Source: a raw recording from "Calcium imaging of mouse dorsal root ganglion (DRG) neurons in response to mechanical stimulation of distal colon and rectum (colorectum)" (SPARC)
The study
The authors image whole mouse DRGs ex vivo, still connected to the colorectum, while the gut is distended, sheared by fluid flow or exposed to chemicals, to characterise colorectal sensory neurons and map where they lie in thoracolumbar and lumbosacral ganglia.

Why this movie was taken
It is one of many recordings across mice, ganglia and stimuli, and was not chosen for what it shows. It films the S1 DRG of a female, 15.7 weeks old, saline group. VGLUT2 sensory neurons express GCaMP6f (brighter when calcium rises); widefield. The stimulus, read from the file name, is mucosal shear (fluid flow along the colorectal lining; 20-30 ml/min in the record). Onset is not recorded. "lyr2" may mean a second focal layer (unsure). Top: fluorescence as deposited, reduced in size. Bottom: same field, aligned, showing local rise over baseline relative to surroundings (black none, white 4%), lightly smoothed; it hides field-wide changes, and movement, focus shifts or debris can light it up. 175 frames, 0 to 34.8 s, one kept in 12 of 2100, so brief events may be missed. The record's frame rate and pixel size do not fit this file; scale unknown. Only a small share of the ganglion's neurons serve the colon.

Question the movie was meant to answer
Do any neurons in this ganglion change their calcium signal during mucosal shear of the colorectum, and if so, where and when?

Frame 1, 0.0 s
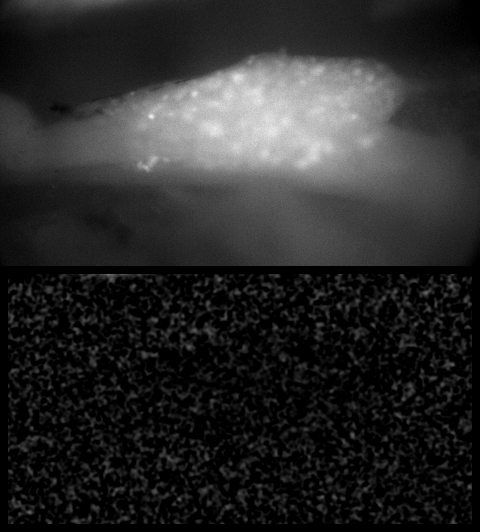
The S1 dorsal root ganglion holds the cell bodies of sensory neurons, each with one axon that splits, sending a branch to the periphery and another to the spinal cord. From other work, S1 colorectal afferents run mainly in the pelvic nerve, and some have endings in or near the mucosa that fluid shear can deform. Deformation opens mechanosensitive channels, and if spikes follow they travel up the axon and can invade the soma. Calcium then enters through voltage-gated channels, and GCaMP6f should brighten within a fraction of a second and fade more slowly as calcium is cleared. Because these somata normally lack synapses with each other, a shear response should appear as scattered single cells, not a spreading wave.

At present no neuron stands out as active. The packed somata glow at differing levels, but this resting brightness probably reflects reporter amount, depth and autofluorescence as well as calcium, so the brightest cells need not be firing. The rise map shows only fine speckle, as strong outside the ganglion as within it; the brighter streak at the map's edge lies off the ganglion and is not neuronal. Whether flow has begun is unknown, so this cannot be called a pre-stimulus baseline.

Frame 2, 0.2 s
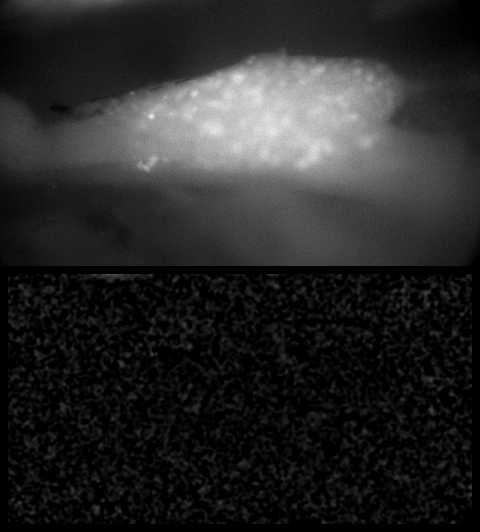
The ganglion stays quiet over this fifth of a second: no soma brightens as a discrete spot, the same cells keep the same relative GCaMP6f levels, and the speckle in the rise map reshuffles without settling on any cell body. The interval is long enough for a strong burst of spikes to begin lifting somatic GCaMP6f, so no neuron resolved here appears to have started one. One or two spikes could still go undetected, because the calcium they admit may raise the signal by less than this widefield noise, especially in deeper cells whose light blurs into their neighbours'.

The silence does not show that colorectal afferents ignore shear. Flow may not have started, the few colon-serving cells may lie outside this focal layer, or their endings may not have been deformed enough to fire. The streak beyond the ganglion persists, and still has no neuronal source.

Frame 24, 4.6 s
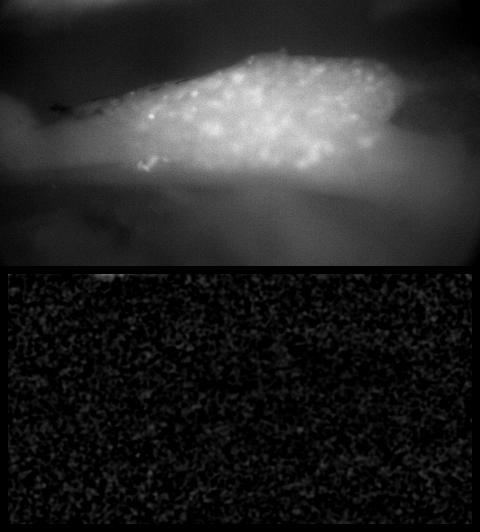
No neuron mounts a recognisable calcium response over these 4.4 seconds. The somata keep their relative GCaMP6f levels, and no cell body brightens and then fades as it would after a spike burst. One spot in the upper middle of the ganglion deserves caution: a faint rise appears there beside a roughly soma-sized dark patch at 1.0 s, is lost at 1.6 s, returns at 2.4 and 3.2 s, and is weak again by 4.6 s. A paired gain and loss that flickers this way is more like a local focus change, or something drifting over the tissue, than a neuron firing. The ganglion as a whole holds its position meanwhile, so a shift of all the tissue is not the cause. A small calcium fluctuation in one cell cannot be excluded.

The longer quiet stretch makes sustained, strong firing in the resolved cells unlikely so far. If shear is already under way, any responding afferents here are probably few, weakly driven or out of focus; if it is not, this is simply the ganglion at rest.

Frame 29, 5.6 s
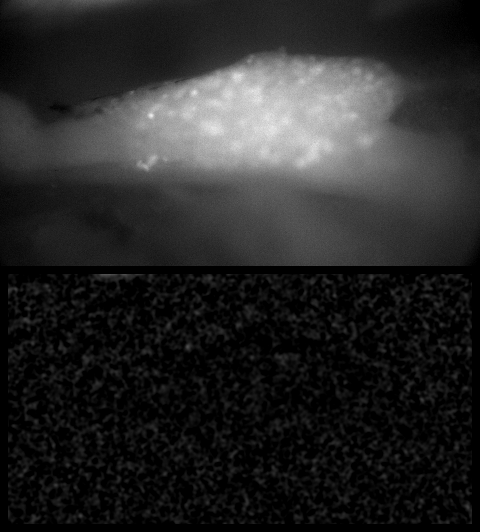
The ganglion is tugged out of its resting position between 5.4 and 5.6 s, its first clear mechanical event. Having held still until now, it jumps by about a twentieth of a soma's width, more in its left half than its right, while the tissue below stays put. Flow starting through the attached colorectum could pull on the nerve like this, so this probably marks shear onset, although no stimulus record confirms it.

No neuron has answered yet: the resolved cells keep their relative GCaMP6f levels. The doubtful spot in the upper middle of the ganglion returns at 4.8 s, is clearest at 5.0 s and has largely faded by 5.4 s, before the jump. Its small gain again sits directly beside a soma-sized loss, and the two strengthen and weaken together. One neuron's calcium entry gives no reason for its neighbour to dim in step, so a local focus or surface effect remains likelier. The quick fade alone would not exclude firing, because GCaMP6f in these somata can follow separate spikes at up to 4 per second (PMC6513768).

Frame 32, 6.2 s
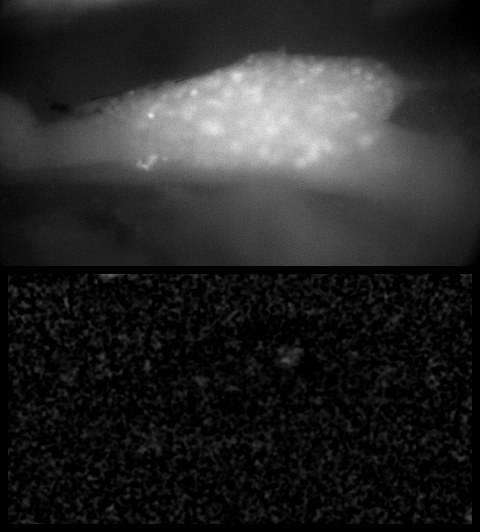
The ganglion settles into its new, displaced position, moving only slightly further by 6.2 s, and no neuron yet gives a clear calcium response. If the jump marks the start of flow, the mucosa has been sheared for little more than half a second. The doubtful patch in the upper middle of the ganglion rises again: barely present at 5.6 s, distinct by 5.8 s, and still there at 6.0 and 6.2 s. A gradual climb held over several frames could be modest firing.

The rise is only around 1%, however, it grows while the tissue is still settling, and at 6.2 s a soma-sized loss lies right beside it. One neuron's calcium entry would not explain that pairing, whereas a slight tilt or focus change where a brighter cell borders a dimmer one would. A local optical effect therefore remains the likelier cause. The other resolved somata stay near rest, so no wider afferent response to shear has begun.

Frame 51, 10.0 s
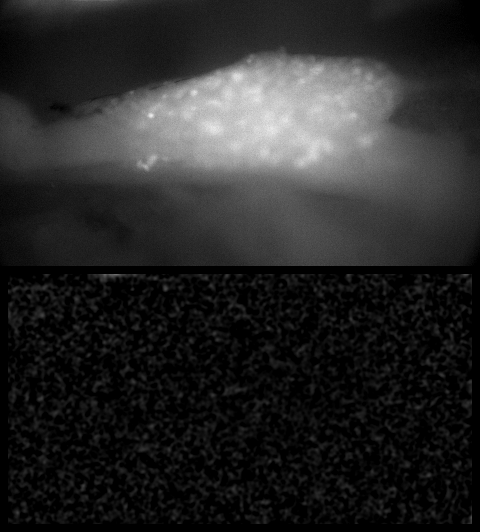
One small neuron in the left-centre of the ganglion now fires, the first convincing response. Its compact, soma-sized rise is barely above the speckle at 6.2 s, distinct by 6.4 s, strongest at 7.4 s (about 2%), still clear at 8.0 s and nearly lost by 8.8 s; a smaller rise follows at 9.0 to 9.4 s, and the cell is quiet by 10.0 s. A spike train that lets calcium into the soma, a pause in which it is cleared, and a shorter second burst would give this course.

The response begins about 0.8 s after the ganglion was displaced. If that jump marks flow onset, mucosal shear probably drives the cell, directly or by stretching the gut wall as the lumen fills. The displacement itself is a poor explanation: the spot has no matching loss, it brightens after the tissue has moved, and it falls back while the tissue stays displaced. The upper-middle patch, with its neighbouring loss, weakens at 8.0 s while the neuron stays bright, so the two are partly independent. Spontaneous firing remains possible.

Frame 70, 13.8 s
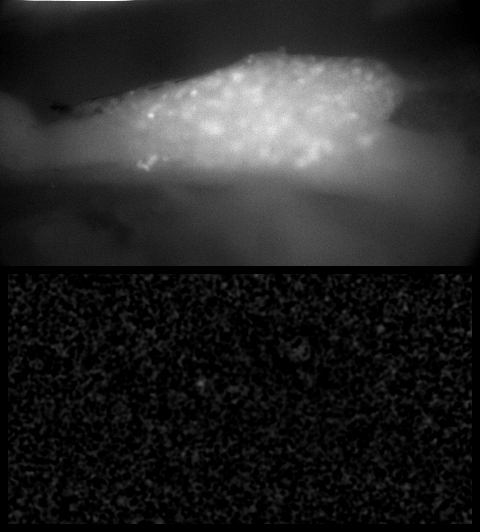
The same small left-centre neuron keeps firing in weak, separate bursts. Its soma-sized rise is faint at 11.2 s, distinct at 12.0 s, lost at 12.6 s, then returns at 13.2 s and is clear at 13.8 s, at roughly 1%. Return to one position without a neighbouring loss suits a cell firing short bursts with calcium cleared between them.

The ganglion stays in its displaced position with only slight drift, so the pauses do not come from the tissue moving back. The upper-middle patch is not evident at 12.0 or 13.2 s; at 13.8 s it reappears as a ring around a dark centre, probably an optical effect, since rings are not how a filled soma brightens. The neuron's bursts are smaller than its first response, as in an afferent adapting to a maintained stimulus, but the cause of the decline is not shown. No other soma clearly joins it, so any shear response here is confined to very few cells.

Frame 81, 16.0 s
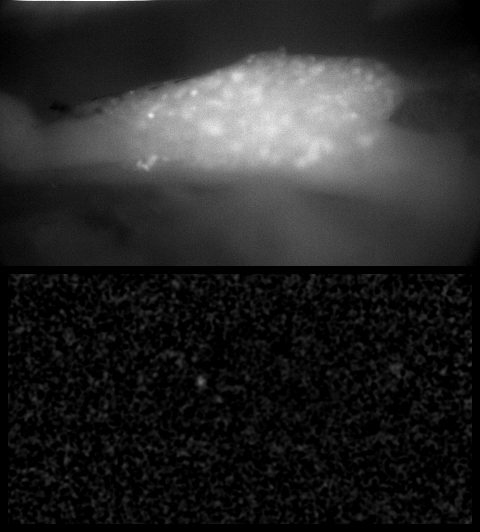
The small left-centre neuron again shows the only distinct calcium rise. It holds its signal from 13.8 to 14.6 s, falls almost to the speckle by 14.8 s, is lost at 15.2 s, and returns to roughly 1.5% at 16.0 s. The upper-middle patch is no longer evident from 14.2 s onward, and the ganglion stays displaced throughout, so the cell's signal depends on neither, which favours a real neuron firing in separate bursts.

The drop within a few tenths of a second is compatible with calcium clearance here: in other recordings from this kind of preparation, GCaMP6f in the soma separates single spikes at up to 4 per second (PMC6513768). The stronger episodes lie roughly two seconds apart, which could be intrinsic bursting, pulses in the flow or small contractions of the gut; nothing here tells these apart. A fainter spot just beside it at 15.6 and 16.0 s could be a neighbouring cell, but barely exceeds noise. No wider recruitment appears.

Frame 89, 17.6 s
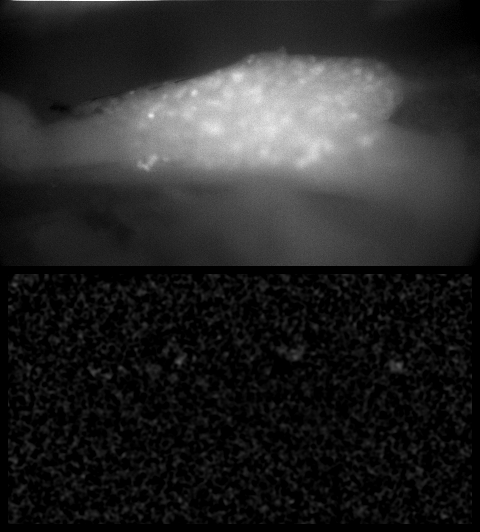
The small left-centre neuron fires two closely spaced bursts and then stops. Its calcium rise peaks around 16.0 to 16.2 s and again near 16.8 s, weakens after 17.0 s, and is nearly gone by 17.4 s. As it fades, the ganglion slips slightly back toward its earlier position, by much less than the 5.5 s jump. That larger jump did not by itself light the cell, so the slip probably does not explain the signal; a brief change in gut tension might underlie both the slip and the pause, but this is a guess.

Other weak signals are harder to read. The soma-sized loss in the upper middle appears at 16.4 s while the neuron is still bright, and its gain returns at 17.4 s. A rise of about 1% just up and left of the neuron flickers from 16.2 s onward. Another, at the ganglion's right end, is steady from about 16 to 17.6 s and could be a modestly active cell. Several spots along the ganglion's margin change together near 17 s, however, and that pattern fits movement rather than recruitment of afferents.

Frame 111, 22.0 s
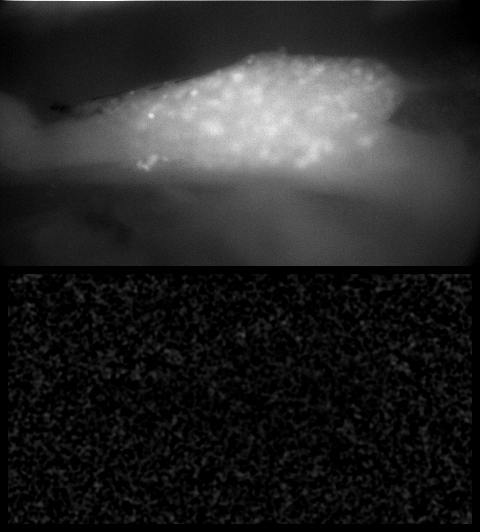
The left-centre neuron pauses for about four seconds, while a site at the ganglion's right end rises and slowly declines. That compact rise is strongest around 18.4 s at roughly 1.5%, still clear at 19.0 s, weaker through 19.8 and 20.6 s, and nearly lost by 22.0 s. A neuron firing at a low, falling rate could give this course. Clearance after one burst fits less well, because GCaMP6f in these somata usually fades faster than several seconds.

No clear neighbouring loss accompanies the right-end spot, and the upper-middle patch fades by 18.4 s while it stays bright. Yet it lies on the ganglion's steep margin, and the weak site just up and left of the left-centre neuron rises and falls over much the same seconds without being obviously cell-like. A slow drift or tilt could therefore produce both, and the right-end cell remains only a possible responder. At 21.6 to 21.8 s the left-centre neuron shows a weak rise of about 0.5%, just above the speckle, so it may be starting to fire again.

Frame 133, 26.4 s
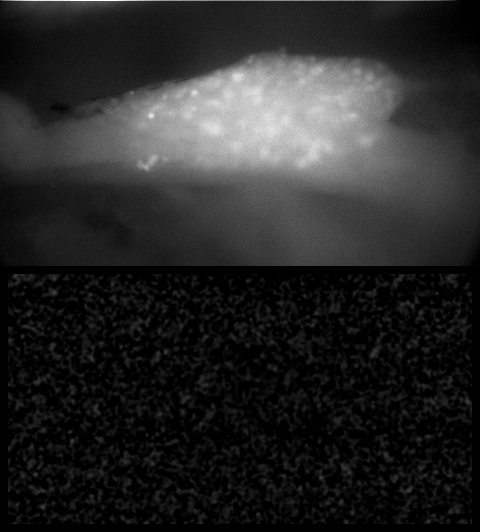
The left-centre neuron is mostly quiet for these 4.4 seconds but not silent. Weak rises of about 0.5% return to its position at 23.4 to 23.8 s and at 26.0 to 26.2 s, only just above the speckle. They suit sparse spikes in a cell that fired harder earlier, as an adapting mechanosensory afferent might, though neither is convincing alone.

The ganglion keeps its displaced position, so the probable stimulus seems to be still on while the neuron's activity is low. The right-end site does not brighten again after its decline; a brief period of firing or a tissue drift that ended would look the same. A faint patch at the ganglion's upper left margin at 22.0 s and a small spot near there at 25.6 s do not persist, so neither shows a lasting somatic signal. The upper-middle patch is quiet too. Sustained, strong firing remains unlikely in the resolved neurons; out-of-focus afferents could still escape notice.

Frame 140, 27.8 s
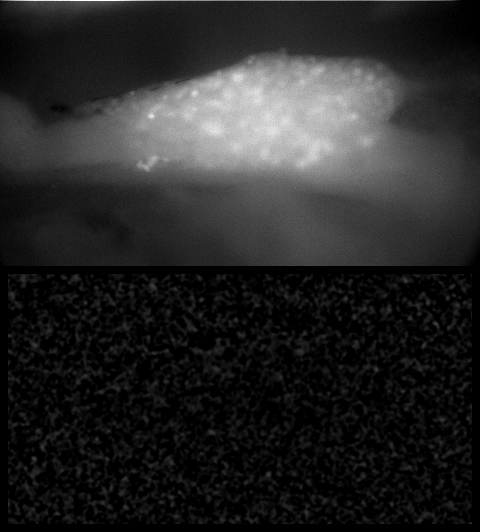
The left-centre neuron fires one more weak burst, and then the ganglion begins to slide back to where it started. The soma-sized rise builds from near the speckle at 26.8 s to roughly 1% at 27.2 s, is dimmer at 27.4 s and nearly gone by 27.8 s. The tissue starts to return at 27.4 s and is most of the way back by 27.8 s, about 22 s after the jump at 5.5 s. A second shear recording of this ganglion shows a similar displacement of the same length, so this probably marks the flow being switched off, and the neuron falls quiet with it.

The loss with a thin rim of gain that develops at the ganglion's upper margin by 27.6 s and persists at 27.8 s comes from this movement; no single neuron's calcium entry would produce it. No other soma brightens as the tissue moves back, so the end of the stimulus recruits no resolved afferent.

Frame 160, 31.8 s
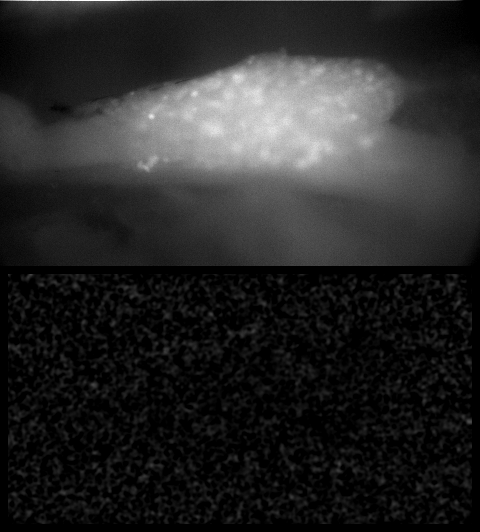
The left-centre neuron stays silent now that the ganglion has settled back near its starting position, reached by about 29 s. Its firing has thus been confined to the time the tissue was displaced, as expected of an afferent driven by flow rather than one bursting steadily on its own.

One weak, localised rise remains, at or just inside the ganglion's upper left margin. It stands out at 28.4 s, weakens at 29.2 s, is clearest at 30.4 s at roughly 1 to 1.5%, and is barely above the speckle at 31.8 s. A small neuron firing sparse spikes could produce this, but the site lies where ganglion meets dark background, and its brightness changed by several per cent when the whole ganglion jumped at 5.5 s. A slow settling of the margin is therefore the likelier cause. An equally bright spot over the attached nerve at 31.8 s shows how close this signal is to noise.

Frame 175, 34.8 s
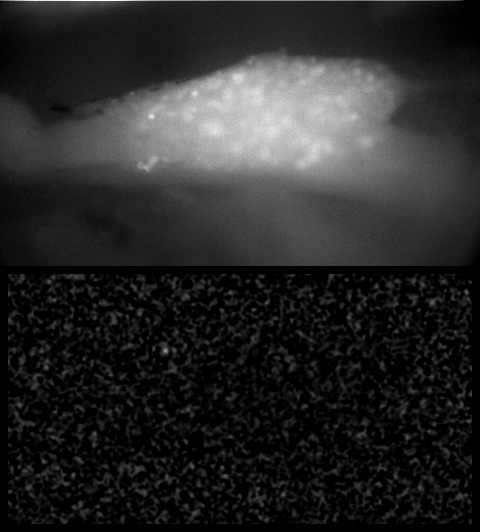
The recording ends with the ganglion still and the left-centre neuron silent, as it has been since the tissue moved back. The site at the upper left margin keeps returning: it rises by 32.4 s, is nearly lost at 32.8 s, and is present from 33.2 to 34.8 s, reaching roughly 1.5 to 2%. A small neuron firing sparsely could look like this. However, at 32.4 and 34.4 s the gain stretches into a thin streak along the margin, which fits a settling tissue edge better than one soma. The upper-middle patch also reappears faintly at 33.2 and 34.4 s. The final peak is uncertain, because background speckle rises everywhere in that frame.

Across the movie, the left-centre neuron is the best responder: silent before the displacement, firing in bursts that weaken while it lasts, and silent after it. If the displacement marks flow, shear probably drove this cell. The right-end site's slow rise near 18 s is less certain. Weakly driven or out-of-focus colorectal afferents remain possible.

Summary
Each neuron in the S1 ganglion sends one axon branch to the periphery and one to the spinal cord. From other work, shear on a colorectal afferent's ending can open mechanosensitive channels; if spikes then invade the soma, calcium enters and GCaMP6f brightens.

The ganglion was quiet and still until it jumped by a small fraction of a soma's width between 5.4 and 5.6 s. It stayed displaced for about 22 s and returned from 27.4 s. Another shear recording of this ganglion shows a similar displacement of the same length, so this probably marks the flow. About 0.8 s after the jump, one small left-centre neuron began to fire, gaining about 2% at 6.4–8.2 s. It burst again at 9.0–9.4, 11.2–12.4, 13.2–14.6 and 15.6–17.2 s, paused, gave weak rises at 21.6, 23.6 and 26.2 s and a last burst near 27.2 s, then stayed silent. A right-end site rose from about 16 s, was strongest near 18.4 s and declined until about 22 s. Signals at the upper left margin and in the upper middle look like movement or optical effects.

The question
Yes, probably one. The left-centre neuron fired in repeated bursts only while the ganglion was displaced, most strongly at the start (see 7.8, 11.8 and 16.0 s). The onset is inferred from the tissue, not recorded, so the link to shear is likely rather than proven. Movement explains its signal poorly: it brightened after the jump, switched on and off while the tissue stayed displaced, and had no neighbouring loss. A cell at the same place also responds in the other shear recording and in two recordings that are probably distension. The right-end site (16–21 s) is a weaker candidate on the ganglion's margin. No widespread recruitment was seen, but deep, out-of-focus or briefly firing afferents could have been missed.

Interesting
1. The left-centre neuron seems to answer both shear and probable distension. That would make it muscular-mucosal, a class that an earlier study with this method found in L6 but not in S1 (PMC6513768). Alternatively, flow may stretch the wall and drive a muscular afferent. My confidence that it serves the colorectum is fairly high, in its class low. Logging lumen pressure during flow, and stroking the opened mucosa without stretch, would separate these.

2. Its bursts come roughly two seconds apart and weaken with time. Pulses in the flow, gut contractions or intrinsic bursting with adaptation could cause this. I am moderately sure of the rhythm, unsure of the cause. Full-rate traces with pump pulses and gut movement recorded, and then the muscle relaxed with nifedipine, would test it.

3. The right-end site rises and fades over about six seconds, far slower than the bursts. It might be a cell firing at a low rate, or a drifting margin, since another weak site follows a similar course. My confidence is low. A calcium-insensitive marker, or repeating the flow with the nerve blocked, would decide.

